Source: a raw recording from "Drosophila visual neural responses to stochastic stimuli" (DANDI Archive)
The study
The authors change ion channel expression in single cell types of the fly's motion-detection circuit and ask how the timing of these inputs sets the speed tuning of motion detection. T4 (light edges) and T5 (dark edges) are direction-selective; Mi1 is one of the excitatory inputs to T4.

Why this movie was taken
It is one of many recordings, from manipulated flies and genetic controls, and was not chosen for what it shows. Here a living female fly overexpresses the potassium channel slowpoke in Mi1, while GCaMP6f (brighter when calcium rises) reports from T4 and T5 in the optic lobe. Left panel: fluorescence, fixed contrast. Right panel: change from baseline (dF/F against each pixel's 25th percentile in the clip), black -78.9%, white +551.6%. The clip covers 0 to 59.69 s in 195 frames, about 0.31 s apart, each averaging 4 raw frames (1-780 of 12762; the 13 Hz rate is taken as correct, though the series header says 3 Hz). The session included isolated bars, but what was shown during this clip is not stored. The stored frames appear already motion-corrected: black margins and jumps can remain, and 343 raw frames were moved back. Stripes or uniform flicker are probably stray stimulus light. Scale not recorded; orientation may be rotated or mirrored.

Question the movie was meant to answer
When and where does calcium change in T4 and T5 neurons during visual stimulation when Mi1 overexpresses slowpoke?

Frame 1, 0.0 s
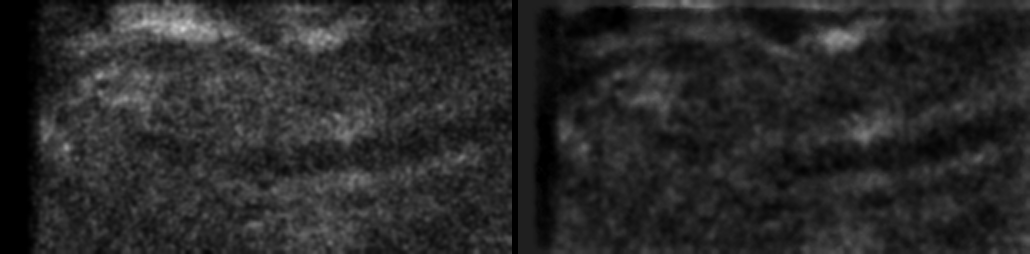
T4 and T5 are the fly's first direction-selective neurons, and here their GCaMP6f reports calcium in the living optic lobe. From other work, T4 dendrites in the deepest medulla layer compare signals from neighbouring points in visual space, with Mi1 supplying fast excitation for light edges; T5 does the same for dark edges in the first lobula layer, without direct Mi1 input. Four subtypes of each, tuned to different directions, send axons to four lobula plate layers. Slowpoke is a calcium-activated potassium channel, so extra copies in Mi1 probably change how quickly it repolarizes and so the timing of T4's input. T5 offers a partial internal comparison.

At the start the arbors are mostly near their resting calcium. Labelled neuropil forms faint, roughly parallel curved bands separated by a darker strip, consistent with layered T4/T5 processes, though I cannot tell which layers or which cell type they are. A few patches, including one along the upper band and one on the middle band, sit above their own baseline in the dF/F panel, which could be local activity or, near the margin, tissue shift. No band is active along its whole length, and one frame cannot show whether a stimulus is driving these patches.

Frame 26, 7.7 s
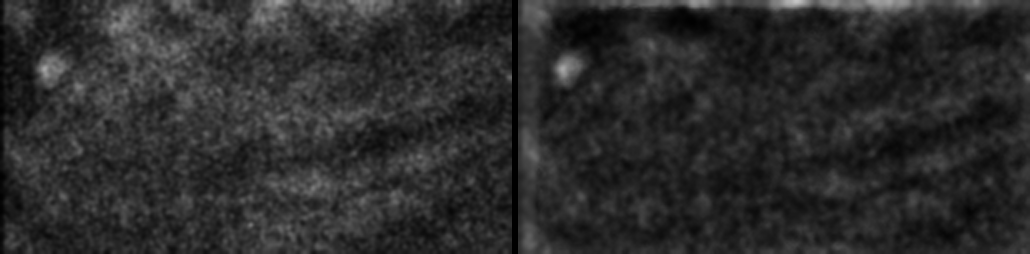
The T4/T5 arbors show no sustained calcium rise over these 8 seconds. The patch on the middle band had faded by 1.2 s, quickly enough for GCaMP6f to follow a brief calcium transient. That band brightened modestly again near 5.2 s, but the brain was shifting between these moments, so tissue passing through the focal plane explains both about as well. The bright upper tissue moves in and out of the field, so its dF/F at the margin is mostly displacement; the first note's upper patch is weak evidence of activity.

The new feature is a compact, rounded body just outside the neuropil edge, bright at 7.7 s. It is probably a labelled T4/T5 cell body, or a neurite bundle cut across, brought into focus by the moving brain; a fainter patch lay nearby at 2.5 s. A calcium rise in that one cell remains possible, but the neighbouring bands stayed dim, so nothing here suggests a coordinated visual response or shows an effect of slowpoke in Mi1.

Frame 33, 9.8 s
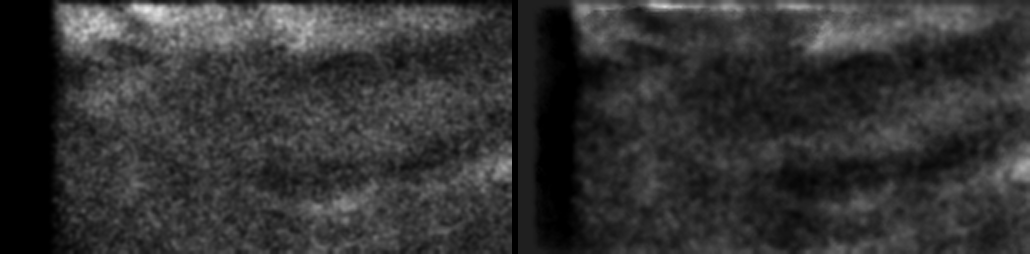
The brain is moving under the T4/T5 arbors, and most of what changes follows that motion. The compact body beside the neuropil stretched into a streak by 8.0 s and was gone by 8.3 s. GCaMP6f can dim that fast, but calcium decay alone would not reshape a cell body, so it more likely crossed the focal plane, weakening the single-cell calcium rise I left open.

From 9.2 to 9.8 s the tissue slid steadily sideways, as the widening empty margin shows, and brightly labelled neuropil entered along the upper edge. The bands rose above baseline while the dark strips beside them fell below it, the pairing expected when layers shift across fixed positions. Muscle contraction or gut movement in the living fly probably drives this. The lower band's bright spot at the far side may be different: this stretch stayed clearly dimmer at 5.5 s, when the brain had slid about as far, so a local rise of T4 or T5 calcium is a real possibility. It says nothing yet about Mi1's slowpoke.

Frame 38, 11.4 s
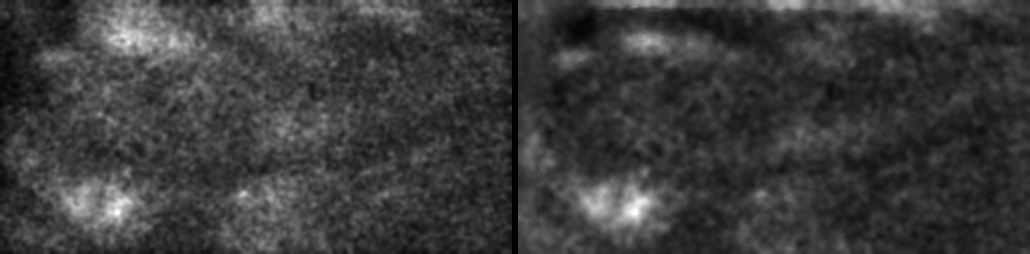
Calcium probably begins to rise at the near end of the T4/T5 arbors as the brain swings back beneath them. The sideways shift peaked near 10.2 s; the tissue then returned within about a second, blurring as it moved, until the empty margin had closed by 11.4 s. The lower band's far spot was still bright at 10.2 s, brighter than that stretch had been in a similar position at 5.5 s, and was lost by 10.5 s; a brief local calcium rise explains this at least as well as displacement, although blur hastened its loss.

A bright patch appeared at the neuropil's near edge at 10.8 s, was smeared farther along at 11.1 s, and became a larger, two-lobed patch on the lower band's near stretch at 11.4 s. The zone moved inward while the upper tissue slid the other way, so displacement does not carry it; activity spreading from column to column probably does. The fading dark strip suggests some shift in depth too, so exposure of other processes may add to the brightness. No effect of slowpoke in Mi1 can be read here.

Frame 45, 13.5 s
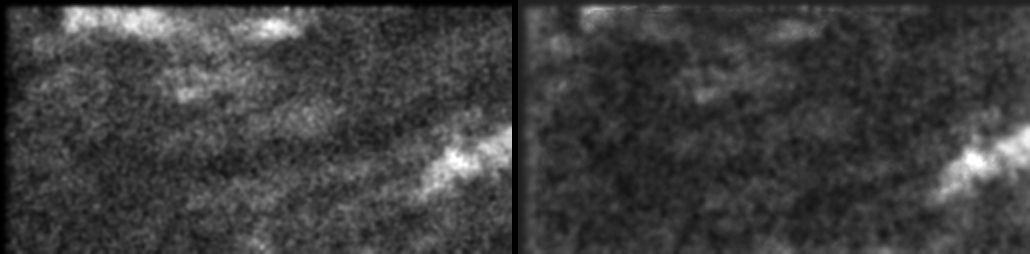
A wave of calcium activity now travels along one T4/T5 band, the first convincing sign of a visual response. The active zone lies at the near end of the lower band at 11.4 s, reaches its middle by 12.0 s, and climbs to the far end by 13.5 s, each stretch dimming within about a second as the next brightens. The brain still jitters, but the bands do not travel with the zone. Beyond the near end, the wave runs in the deeper part of the band, well clear of the dark strip.

Neighbouring columns view neighbouring points in space, so a bar or edge crossing the fly's view would probably activate these neurons in sequence. T4/T5 arbors in five other flies of this study, manipulated and control, also brighten between about 10 and 13 s, which suggests a shared stimulus schedule. The other bands show only weak changes, which fits one direction-tuned layer, though T4 and T5 cannot be separated. A depth shift along a tilted layer is unlikely to produce so ordered an advance. One fly's timing cannot be attributed to slowpoke in Mi1.

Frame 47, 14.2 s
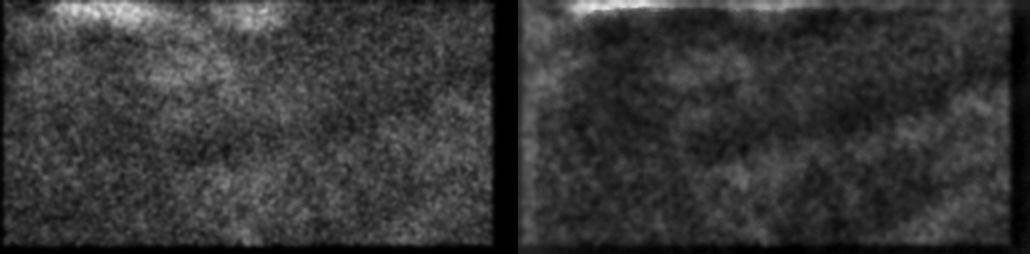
The calcium wave in the T4/T5 band has ended within the imaged tissue, with no second wave following yet. The far stretch of the lower band was strongly active at 13.5 s, had dropped to a diffuse remnant by 13.8 s, and by 14.2 s was close to the surrounding neuropil. The brain slid sideways again, but that carried this stretch inward from the edge, so it did not dim by leaving the field. The movement smeared the 13.8 s signal and so exaggerates the early drop, while the steadier 14.2 s view still shows it dim.

Falling calcium as excitation ended probably explains most of this, since GCaMP6f can decay at this speed; a bar may have passed beyond these columns' view. However, small bright spots on the upper and middle bands weakened too, so a depth change could contribute. The weak diagonal bands and bright upper margin in dF/F mostly reflect displacement, and this decay cannot be taken as a measure of Mi1's slowpoke.

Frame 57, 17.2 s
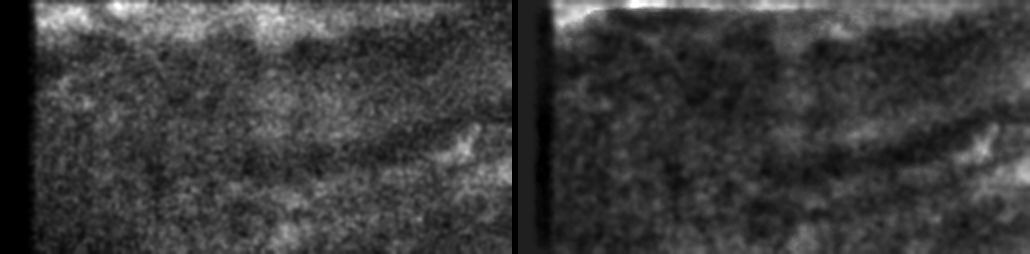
Calcium probably rises again in a few T4/T5 processes, this time as a local cluster and not a travelling wave. The far stretch of the lower band stayed near the surrounding neuropil until 15.1 s, then lit up by 15.7 s as a row of short, finger-like processes, possibly branches of neurons in neighbouring columns. Two spots in a deeper part of the neuropil, beyond the lower band, appeared with them, and a middle-band patch strengthened by 16.6 s. No activity swept in from the near end.

The far cluster remained bright in changing shapes through 17.2 s, while the middle patch and deeper spots weakened. Activity in several layers could mean that a stimulus reached multiple subtypes, but this is a guess. The brain repositioned just as the cluster appeared and slid again by 17.2 s, so a depth change could expose bright processes and reshape them. Neither the cluster's onset nor its persistence can be attributed to slowpoke in Mi1.

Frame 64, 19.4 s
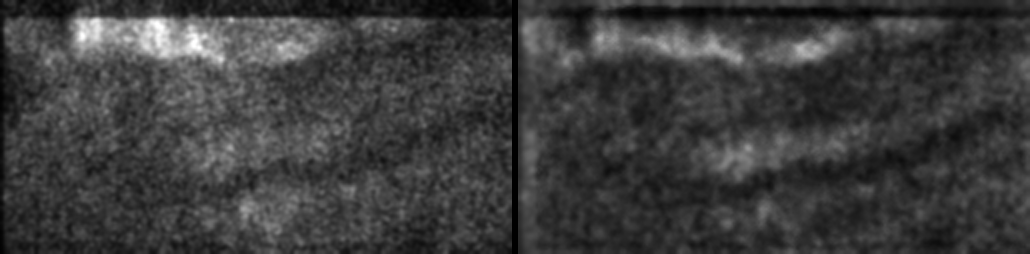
Calcium in the far cluster of T4/T5 processes probably falls back, ending the local response. Between 17.2 and 18.5 s the cluster shrank to a spot and then to a faint rim along the lower band while the brain held nearly still sideways, so decay of GCaMP6f after the excitation explains it better than sideways motion. A spot midway along that band stood out at 17.8 s and had weakened by 18.5 s; this could be a brief activation of a few neighbouring columns, but no activity swept along the layer as in the earlier wave.

The brain then moved abruptly. The layers blurred at 18.8 and 19.1 s, and by 19.4 s the tissue had shifted so that brightly labelled upper neuropil lay farther inside the field. The middle band's rise at 19.4 s comes with this shift, beside a dark strip below baseline, so displacement may account for it, although added calcium is possible. Nothing here isolates an effect of Mi1's slowpoke.

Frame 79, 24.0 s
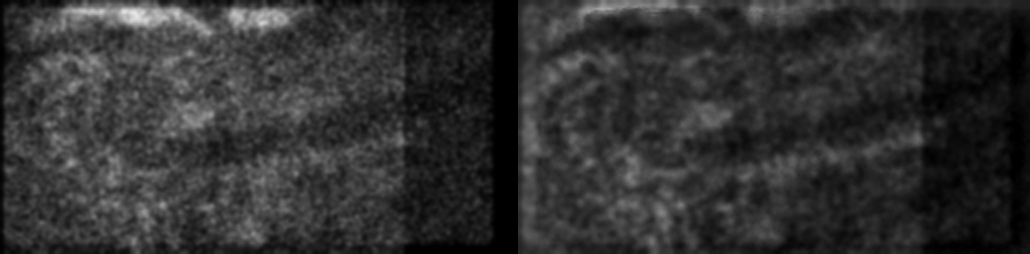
The T4/T5 arbors are mostly quiet at first, apart from brief local events. Two compact spots deep to the lower band brighten at 20.3 s, weaken by 20.9 s and are nearly lost by 21.5 s; a patch beyond the middle band, across the dark strip, peaks with them at 20.6 s. The brain is nearly still over these moments, so short calcium transients in a few processes fit well, although the tissue had only just shifted back. The middle band's rise at 19.4 s vanished with that return, supporting displacement. Through 21.5 to 22.5 s no layer activates.

A thin, hooked process then lights up at the neuropil's near edge at 23.4 s, close to where activity entered before the first wave, and the patch across the strip flares with it. The sideways position had hardly changed, so calcium may be rising there, though a depth change could expose the same neurite. By 24.0 s the hook is gone, the tissue has slid, and fibres at the near stretch of the lower band are brighter. The dim far strip is shift-related, not neuronal silencing, and no slowpoke effect can be read.

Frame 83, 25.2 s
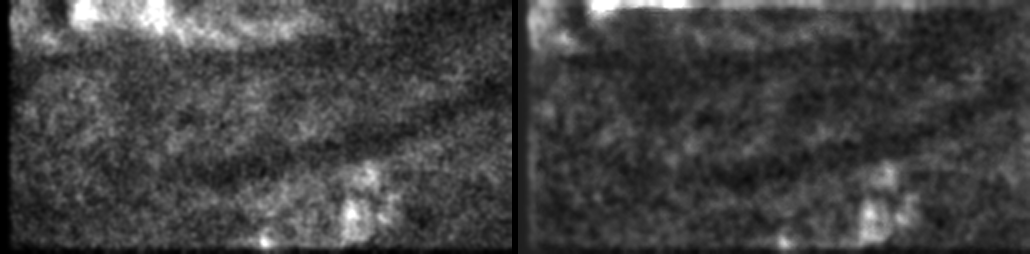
A second calcium wave is running along the lower T4/T5 band, again from the near end toward the far end. Activity lies at the near stretch at 24.0 s; a compact spot within it stands out at 24.3 s, an intense two-lobed body with smaller spots marks the zone farther along at 24.6 s, a beaded field spreads past mid-band at 24.9 s, and by 25.2 s bright clusters sit well on the far side of the middle. Like the first wave, it runs in the deeper part of the band, well clear of the dark strip, and the upper and middle bands change only weakly.

Successive activation of neighbouring columns explains this ordered advance better than a sweep through depth, since the layers themselves moved only a small fraction of the distance. Other flies in this study also brighten at about 24 to 26 s, so a moving stimulus is likely. The brain did jump between 24.6 and 24.9 s, so the sudden loss of the brightest body may include a focal change. The very bright upper tissue at 25.2 s probably moved into view. No slowpoke effect can be read.

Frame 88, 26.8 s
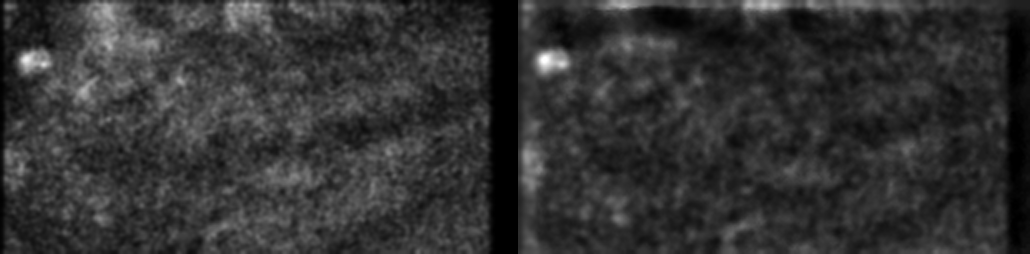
The second calcium wave reaches the far end of the T4/T5 band and dies out. The clusters bright at 25.2 s had dimmed to a diffuse patch lying farther along by 25.5 s; at 25.8 s the far end brightened as that patch was lost, and by 26.2 s it too was fading. From the near stretch this took just under 2 s, in the same direction and at close to the same pace as the first wave. That repeat, in the same deeper part of the band, favours columns excited in turn by a moving stimulus over tissue sweeping through the focal plane, although the view also shifted and blurred.

No layer activates afterwards. A compact, bright body emerges smeared beside the upper neuropil at 26.5 s and is rounded, with two lobes, by 26.8 s, as the tissue slides sideways. It is probably a labelled cell body or a neurite bundle cut across, as suspected at 7.7 s, brought into focus by movement, though added calcium is possible. The Mi1 slowpoke effect stays unreadable.

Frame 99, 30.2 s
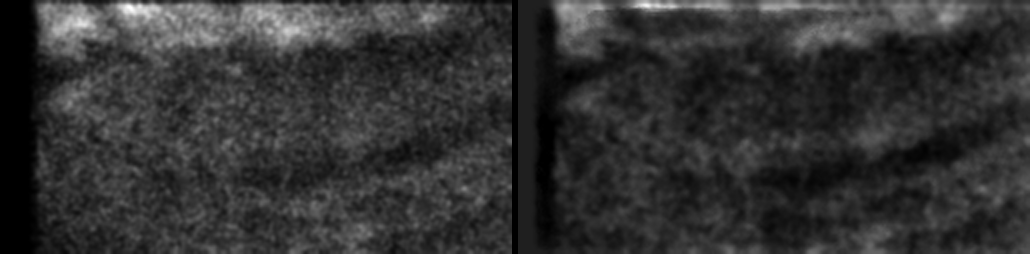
The T4/T5 arbors show at most weak, scattered calcium activity here while the brain keeps moving. The two-lobed body beside the upper neuropil dims in place by 27.4 s and is gone by 28.0 s. A calcium fall could contribute, but a thin process nearby becomes a compact spot over the same step, which favours tissue drifting through the focal plane.

While the view was fairly steady from 28.0 to 28.3 s, a patch deep to the lower band weakened as small spots showed along that band. These may be brief activations of a few processes, but they were faint by 28.9 s and formed no ordered sweep. A thin, curved rim then outlined the neuropil's near end, probably bordering neurites brought into focus.

By 30.2 s, a sideways slide has brought more bright upper tissue into view and sharpened the dark strip between layers, so its negative dF/F is not inhibition. No band-wide response or Mi1 slowpoke effect is evident.

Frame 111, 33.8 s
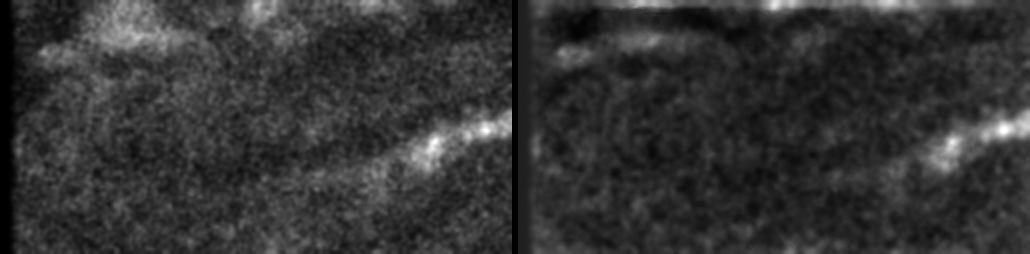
Calcium rises sharply at the far end of one T4/T5 layer, a new candidate for a visual response. The far stretch of the lower band was no brighter than its surroundings through 33.2 s, began to glow at 33.5 s, and by 33.8 s was lit as a narrow, beaded line, probably the processes of several neighbouring columns. No activity swept in from the near end, so a stimulus may have reached these columns first, or excited them together. The line hugs the dark strip, closer than either earlier wave did, so this may be a different, adjacent layer with its own preferred direction, though I cannot tell T4 from T5.

The brain is still moving in depth: a compact body beside the upper neuropil appears at 32.0 s, is lost at 32.6 s, returns in the same place at 33.2 s and is stretched at 33.8 s. Yet the lower band stayed dim in the similar views at 32.0 and 33.2 s, and the sideways shift is shorter than the bright stretch, so calcium explains it better than displacement. Slowpoke's influence through Mi1 remains untestable here.

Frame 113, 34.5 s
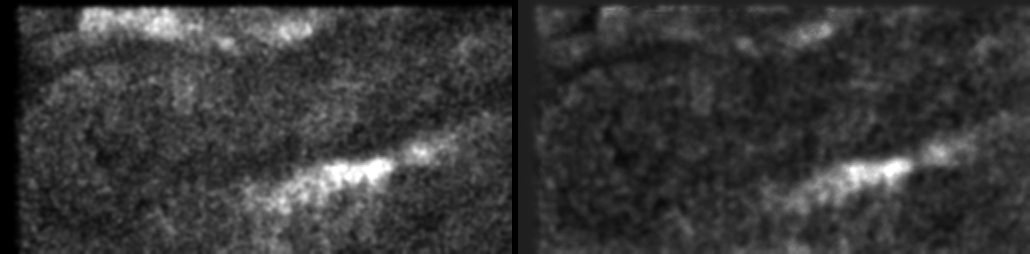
A third calcium wave now runs along the T4/T5 arbors, opposite in direction to the first two. The active zone sits at the far end at 33.8 s, forms two intense clusters farther inward by 34.2 s, and by 34.5 s is brightest mid-band with a weaker front reaching toward the near end, while the far stretch fades behind it. From 34.2 to 34.5 s the upper tissue barely shifts, and slightly the other way, so displacement cannot explain this advance. Several neighbouring columns are probably activated in turn by a moving edge or bar.

This wave runs just beneath the dark strip, at about half the distance from it of the earlier waves, so the lower band probably holds two adjacent sheets that prefer opposite directions. From other work, T4/T5 axons tuned to front-to-back, back-to-front, up and down end in separate lobula plate layers [PMC6361130], which would give this arrangement; I cannot confirm that these are those layers, and a change in focal depth could exaggerate the offset. The other bands change little beyond shifts. Mi1's slowpoke effect remains unreadable.

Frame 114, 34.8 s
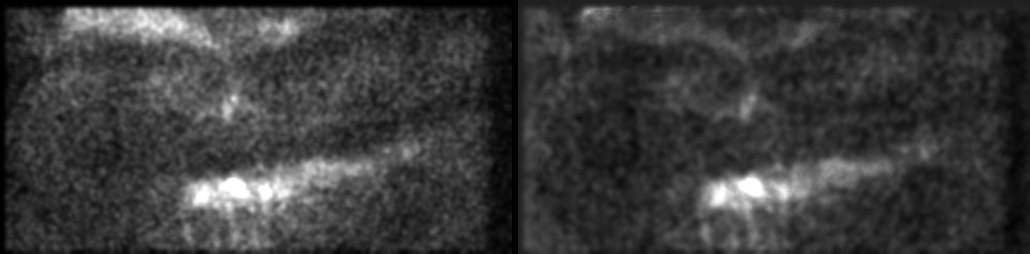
The calcium wave continues toward the near end of the T4/T5 band, switching on fresh columns as those behind it recover. The strongest activity, mid-band at 34.5 s, now sits nearer the near end as three clusters where the band was only weakly active. The former peak has become a dim tail toward the far end. The brain also slid the same way, but only by a small fraction of the wave's advance, so displacement cannot account for it. This strengthens the reading of a moving stimulus exciting neighbouring columns in turn.

Thin, roughly parallel neurites now stand out beneath the active clusters, probably fibres linking the arbors to other parts of the same cells. They cross the deeper sheet that carried the earlier waves without lighting it up, which supports two separate sheets. Such fibres could serve dendrites or axon terminals, so they do not settle which these are. A small spot brightens above the active zone, across the dark strip; it may be a matching response elsewhere, or a process brought into focus. Mi1's slowpoke effect on this timing remains unreadable.

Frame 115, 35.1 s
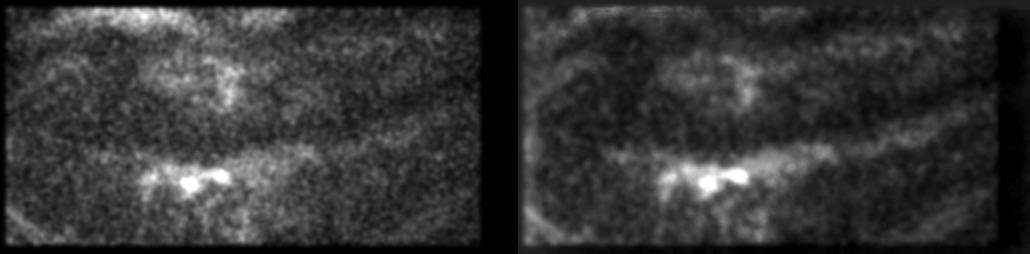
The front of the calcium wave recruits a little more of the T4/T5 band toward its near end, while the columns behind it recover. A weaker cluster now lies ahead of the earlier front, and the trailing cluster has faded into the dim tail. The two brightest clusters may be the same ones as at 34.8 s, carried along and reshaped as the brain shifted, so the peak itself advanced less than in the previous steps. The new activity at the front lies farther ahead than the apparent tissue shift, so calcium probably contributes.

The middle-band spot has become a broader, branched patch above the active zone. This could be a linked response in another T4/T5 layer. However, curved rims also appear at the neuropil's near end and the parallel neurites lose definition, suggesting movement in depth that could expose the same processes. The slower advance therefore cannot be credited to the stimulus or to slowpoke in Mi1.

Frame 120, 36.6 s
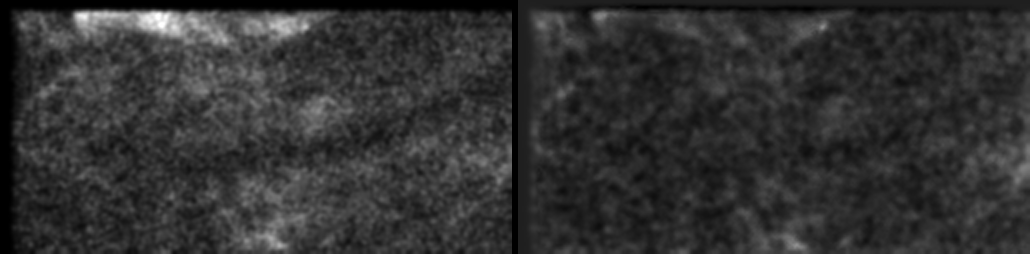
The third calcium wave reaches the near end of the T4/T5 band and dies out, completing its run along the visible layer. The active zone jumps to a branched cluster near that end at 35.4 s, much farther than the upper tissue moves, stays close to it at 35.7 s and is nearly gone by 36.0 s. From the far end this took about 2 s, close to the time the first two waves needed in the opposite direction. The slow step at 35.1 s therefore looks like unevenness within a steady advance, perhaps exaggerated by brain motion. Similar transit times fit bars or edges sweeping both ways at similar speeds. Other flies in this study respond at about 33 to 36 s as well, which supports a shared stimulus.

The middle-band patch peaks at 35.4 s and fades alongside the wave, which modestly favours a linked response in another T4/T5 layer over exposed tissue. The lower band's faint rise at 36.0 s pairs with a darker strip, so it is probably displacement, and by 36.6 s the brain has slid again. Mi1's slowpoke effect cannot be judged from one fly.

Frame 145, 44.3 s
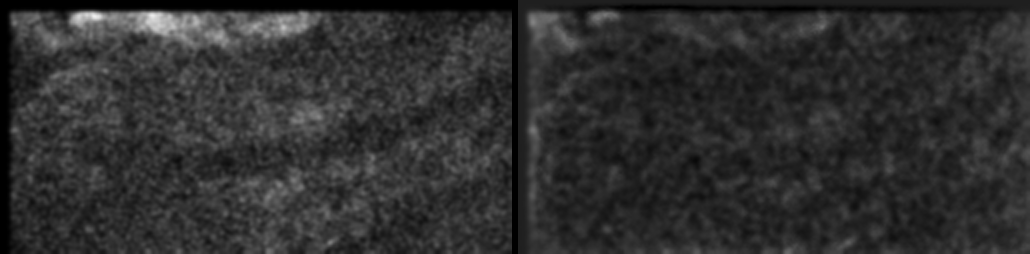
A local calcium response follows the third wave before the T4/T5 arbors come to rest. From 36.6 to 38.5 s the far end of the lower band is raised, and spots deep to mid-band are bright until about 37.2 s. At 36.9 s both exceed their level at 40.6 s, when the brain is back in the same sideways position, so calcium explains them better than sideways displacement. The far cluster is still clear at 38.5 s but lost at 38.8 s with the shift unchanged. A far cluster with deep spots also followed the first wave, so a later stimulus probably excited the same few columns again.

The upper and middle bands look active at 39.1 s, when the tissue has slid far sideways, but dark strips beside them fall below baseline and everything subsides on return, so displacement explains this better. From 40.6 to 44.3 s the tissue is unusually still and dF/F stays near baseline, apart from weak standing patches on the middle and lower bands. The arbors are quiet then, as they are in several other flies of this study, so this is probably a gap between stimuli. It reveals nothing about slowpoke in Mi1.

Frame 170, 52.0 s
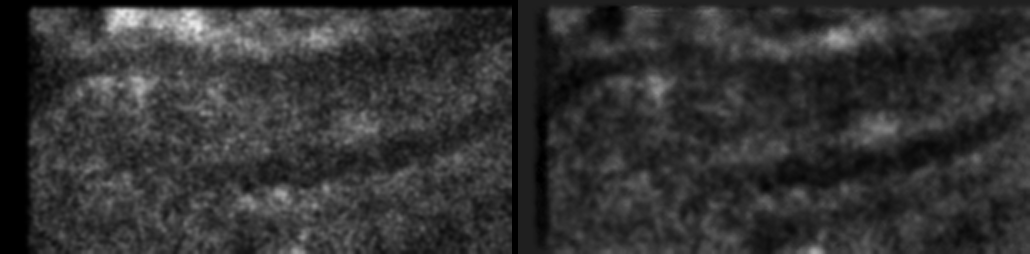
A fourth calcium wave crosses the T4/T5 arbors, running from the far end to the near end like the third and in the same sheet just beneath the dark strip. A deep spot and a patch across the strip flare first, at 45.8 s. The far stretch of the lower band lights at 46.2 s, the zone nears mid-band by 46.8 s with a fading tail behind it, is most intense mid-band at 47.1 s, and reaches the near stretch by 47.7 s. The brain holds nearly still until 47.4 s, so displacement cannot carry it. A fainter zone advances alongside beyond the strip, beginning in the upper band's far end, and the patch there brightens again at 47.4 to 47.7 s, as it did with the third wave.

By 49.2 s a more local response appears: two adjacent clusters mid-band, joined by a process to a bright deep spot. They had been faint just before, though the brain also shifted then. They weaken from 50.5 s and are nearly gone by 51.1 s. The upper and middle bands then brighten beside below-baseline strips, mostly from sideways shift. Other flies respond between about 46 and 51 s too. Mi1's slowpoke effect remains unreadable.

